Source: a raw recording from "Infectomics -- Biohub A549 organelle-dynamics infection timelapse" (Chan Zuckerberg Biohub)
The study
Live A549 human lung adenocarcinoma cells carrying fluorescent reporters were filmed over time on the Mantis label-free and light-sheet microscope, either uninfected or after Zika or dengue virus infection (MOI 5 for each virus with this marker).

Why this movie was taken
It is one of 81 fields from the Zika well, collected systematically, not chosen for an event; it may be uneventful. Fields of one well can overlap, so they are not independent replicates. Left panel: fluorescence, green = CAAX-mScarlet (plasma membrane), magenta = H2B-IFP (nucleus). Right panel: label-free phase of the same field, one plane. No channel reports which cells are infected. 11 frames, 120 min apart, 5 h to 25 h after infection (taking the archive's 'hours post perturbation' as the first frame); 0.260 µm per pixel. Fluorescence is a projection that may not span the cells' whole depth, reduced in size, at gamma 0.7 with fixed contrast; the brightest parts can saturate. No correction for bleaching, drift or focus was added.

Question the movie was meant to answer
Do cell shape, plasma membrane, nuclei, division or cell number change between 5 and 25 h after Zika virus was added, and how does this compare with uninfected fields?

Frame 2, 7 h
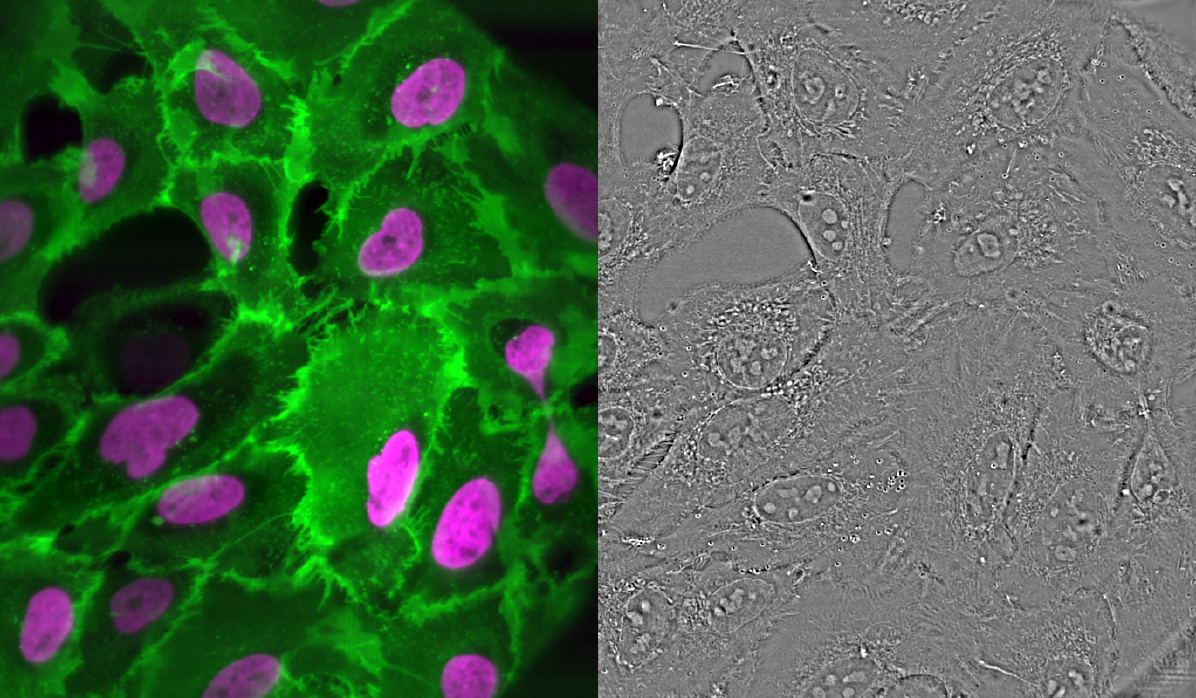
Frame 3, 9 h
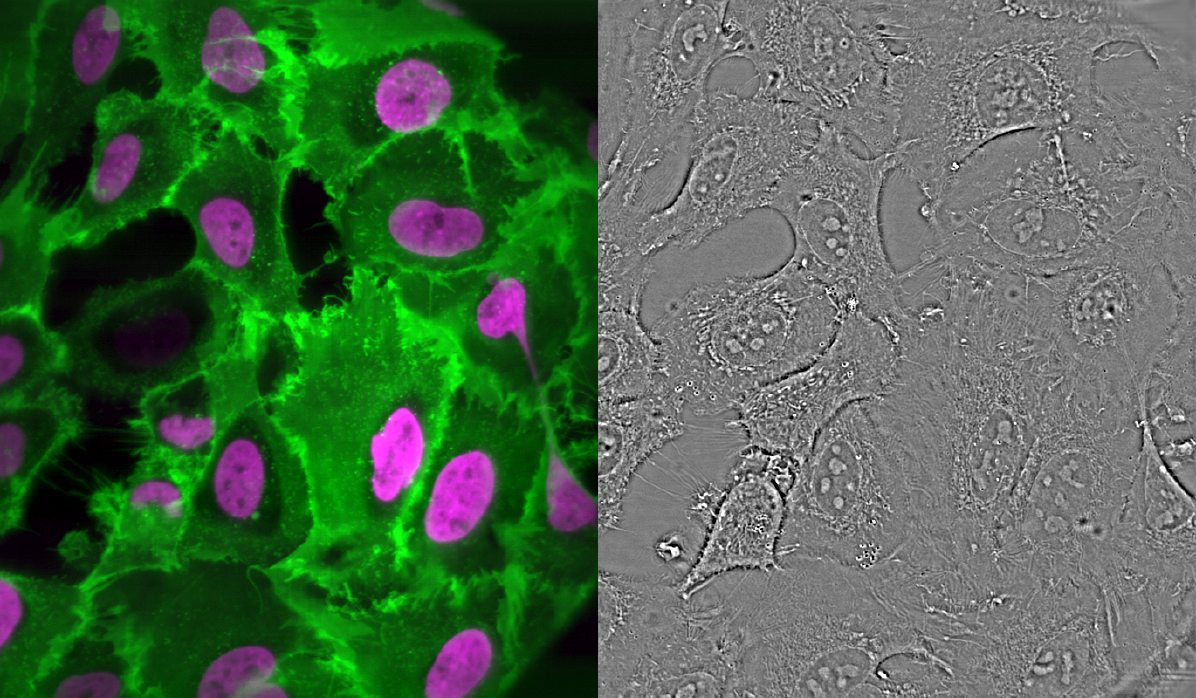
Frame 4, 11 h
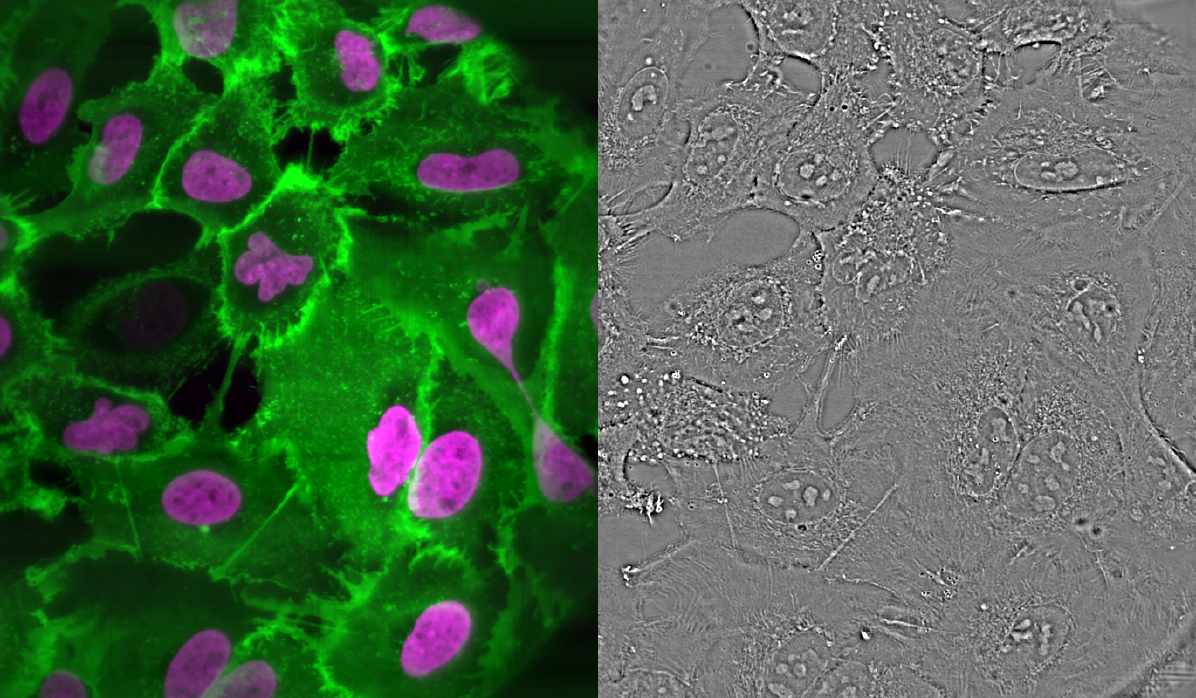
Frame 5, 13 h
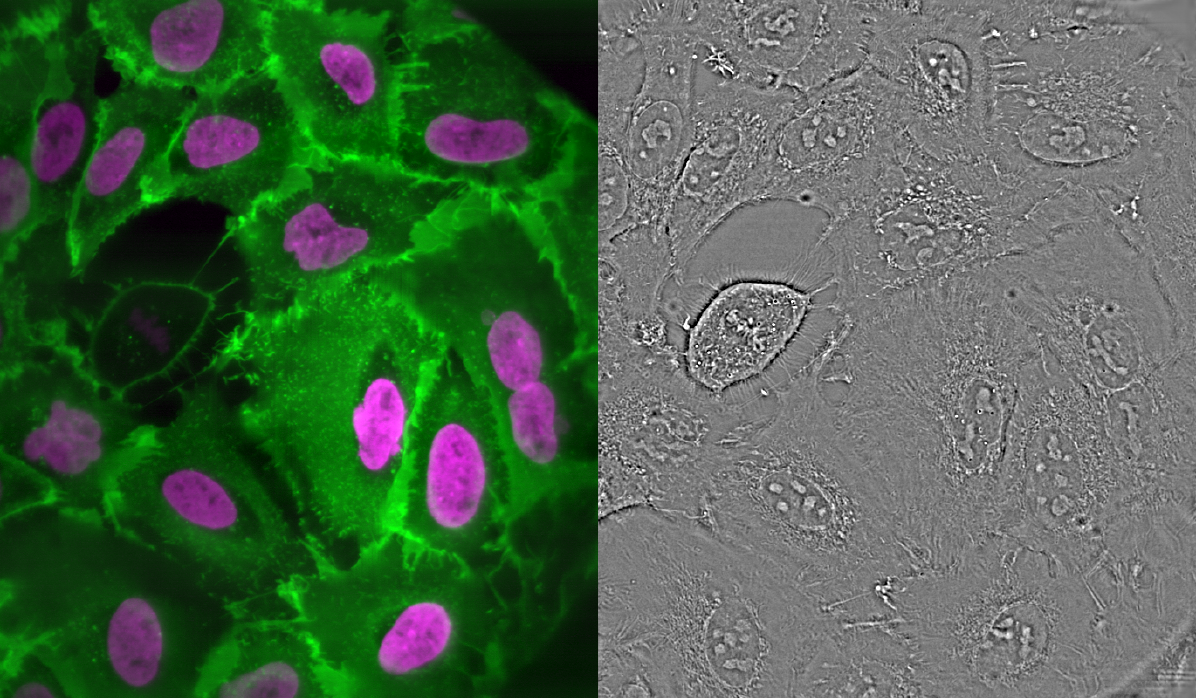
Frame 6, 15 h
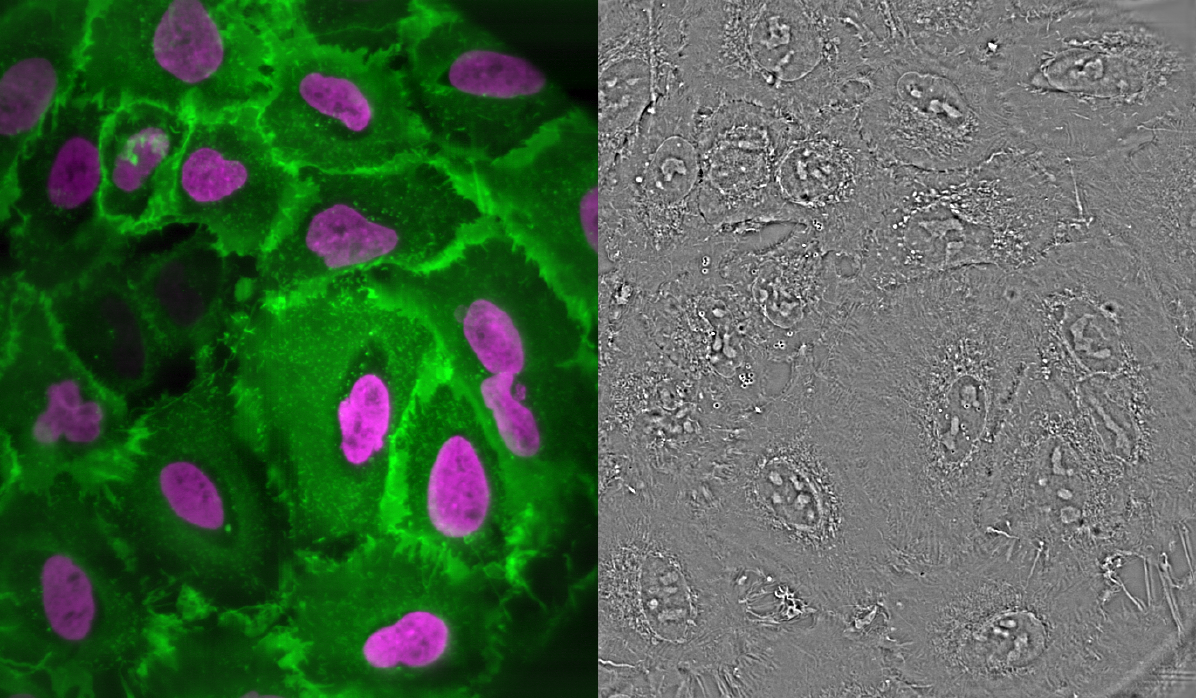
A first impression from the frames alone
A chromatin bridge survives about 18 h of repeated stretching and slackening while its two nuclei end up in one apparent cell. Frames: an H2B-positive thread joins the two sister nuclei at 7-11 h. It is not resolved when they touch at 13 h, shows as a neck at 15 h, is drawn out again at 17-19 h and is slack and curved at 23-25 h. No CAAX border is seen between the nuclei at 25 h. Known from other work: bridges can delay abscission or make the furrow regress. Inference: the bridge acts as a tether that blocks abscission, and the outcome is a binucleate cell. The repeated approach and separation without rupture is the unusual part. Whether Zika contributes is unknown.

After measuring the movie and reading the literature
DNA bridge outlasts a failed cell division
In one dividing lung cancer cell, a DNA strand joined the two new nuclei, the membrane between them could no longer be seen 6 to 8 hours later, and a strand (probably the same one) was still there at the end of filming, a course already described in other cells.

One event was found, and its course is already in print. What cannot be tested comes first: the file has no midbody, lamin or 3D membrane data and no infection marker, so cause, full cytoplasmic continuity and any role of Zika are open.

A cell at the right of the sheet is in mitosis at 5 h. At 7, 9 and 11 h its two daughter nuclei are drawn to points toward each other and joined by an H2B thread well above background. They are furthest apart at 9 h (edge gap 34 µm) and touch at 13 h. A thin thread is resolved again at 17-25 h between the same facing ends, curved at 23 h, beside a small speckled body. In all it is seen in 8 of 10 frames. At 13 and 15 h the nuclei overlap and nothing can be followed, so that the late thread is the original bridge is inferred, not shown. The first reader's 'repeated' stretching is one large excursion and one separation of at most 5 µm.

The membrane evidence is stronger. The lowest CAAX barrier between the nuclei is 0.30-0.35 at 7-11 h and 0.14-0.17 in 7 of 7 frames from 13 h. The border with the neighbouring cell stays at 0.26-0.38 in the same movie, so bleaching is not the reason. In five other movies only 1 of 65 close nucleus pair-frames from 13 h on is as low as 0.21. A simpler line ratio did not separate the cases cleanly: 2.20 at 23 h, 2.23 at 11 h, 2.35 in one control. The likely reading is furrow regression between 11 and 13 h, leaving a binucleate cell. The projection may not span the cell's depth and could hide a tilted border or overlap, and could also merge a protrusion with a bridge. It is unlikely to make a low barrier last 12 h.

No thread appeared in 0 of 5 other movies (two uninfected, two Zika, one dengue) with detectors that together recover 7 of 8 main-movie thread frames. Divisions were not counted, so this gives no rate and says nothing about Zika.

The record reports no result. The nearest paper opened, PMC3343085, filmed H2B-GFP mammary cells: bridges led to furrow regression and binucleation 4.6-12 h after anaphase, with nuclear strings at 21.3 h. PMC7347108 gives bridges a median life of about 10 h with slack and taut segments. What remains is one more example, in A549 cells with a membrane marker. Imaging every few minutes in 3D with BAF and midbody markers would settle the thread's identity, and bridge counts per division across the 81 Zika and 81 control fields would test the virus.

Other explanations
(1) The original bridge broke or retracted at 11-15 h and the late thread is a new nuclear protrusion or part of the speckled body: for, 13-15 h unresolved and a body appears at 15 h; against, it links the facing ends of both nuclei in 5 of 5 later frames. About 20-25%. (2) Two separate overlapping daughters, border hidden by the projection: for, projection may not span depth, and 1 of 65 other close pair-frames also has a low barrier; against, barrier low in 7 of 7 frames while the neighbour border stays high. About 12%. (3) Cytokinesis failed for another reason, bridge a bystander: untested. About 20%. (4) Zika caused it: one event, no infection marker, division at 5-7 h, no division counts; untested. About 10%. (5) Noise, bleaching or spliced frames: about 2%. Not mutually exclusive.

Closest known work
Nearest: PMC3343085 (opened, passages; Pampalona et al. 2012): human mammary epithelial cells with H2B-GFP live imaging; unbroken chromatin bridges led to furrow regression, binucleation 4.6-12.0 h after anaphase (3 binucleated cells in the passage read), and nuclear strings still seen at 21.3 h. Same course and times; differs in cell type, cause (telomere dysfunction or bleomycin), no virus, no membrane marker seen in the passages. Left as new: only another example in A549 with a CAAX marker. Others opened in passages: PMC7347108 bridges live a median of about 10 h with taut and slack segments, outcome studied is breakage; PMC8699595 review listing delay, breakage or furrow regression; PMC8505897 some bridges persist into interphase; PMC12528419 tension on bridged nuclei, likely lower after regression; PMC5180086 Zika raises aberrant mitoses in human neural progenitors, with lagging chromosomes, micronuclei and multipolar spindles, and no bridge or binucleation in the passages found.

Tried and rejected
Thread search in six movies: the first version missed the late threads, the second missed 9 h; both missed 19 h and cannot see into overlapping nuclei. The simple CAAX line ratio overlapped with a control and was replaced by the corridor barrier test with an in-movie control and a test of close nucleus pairs in all movies; 5 of 11 low main-movie pair-frames in a check are probably the pair itself, not checked one by one. The pair's seed points were placed by hand. Width at 19 h (4.55 µm) rejected because it includes the speckled body; late thread intensity not used because of nuclear glare. A guessed PMC id was an unrelated paper. Not run: division counts and infection dependence.

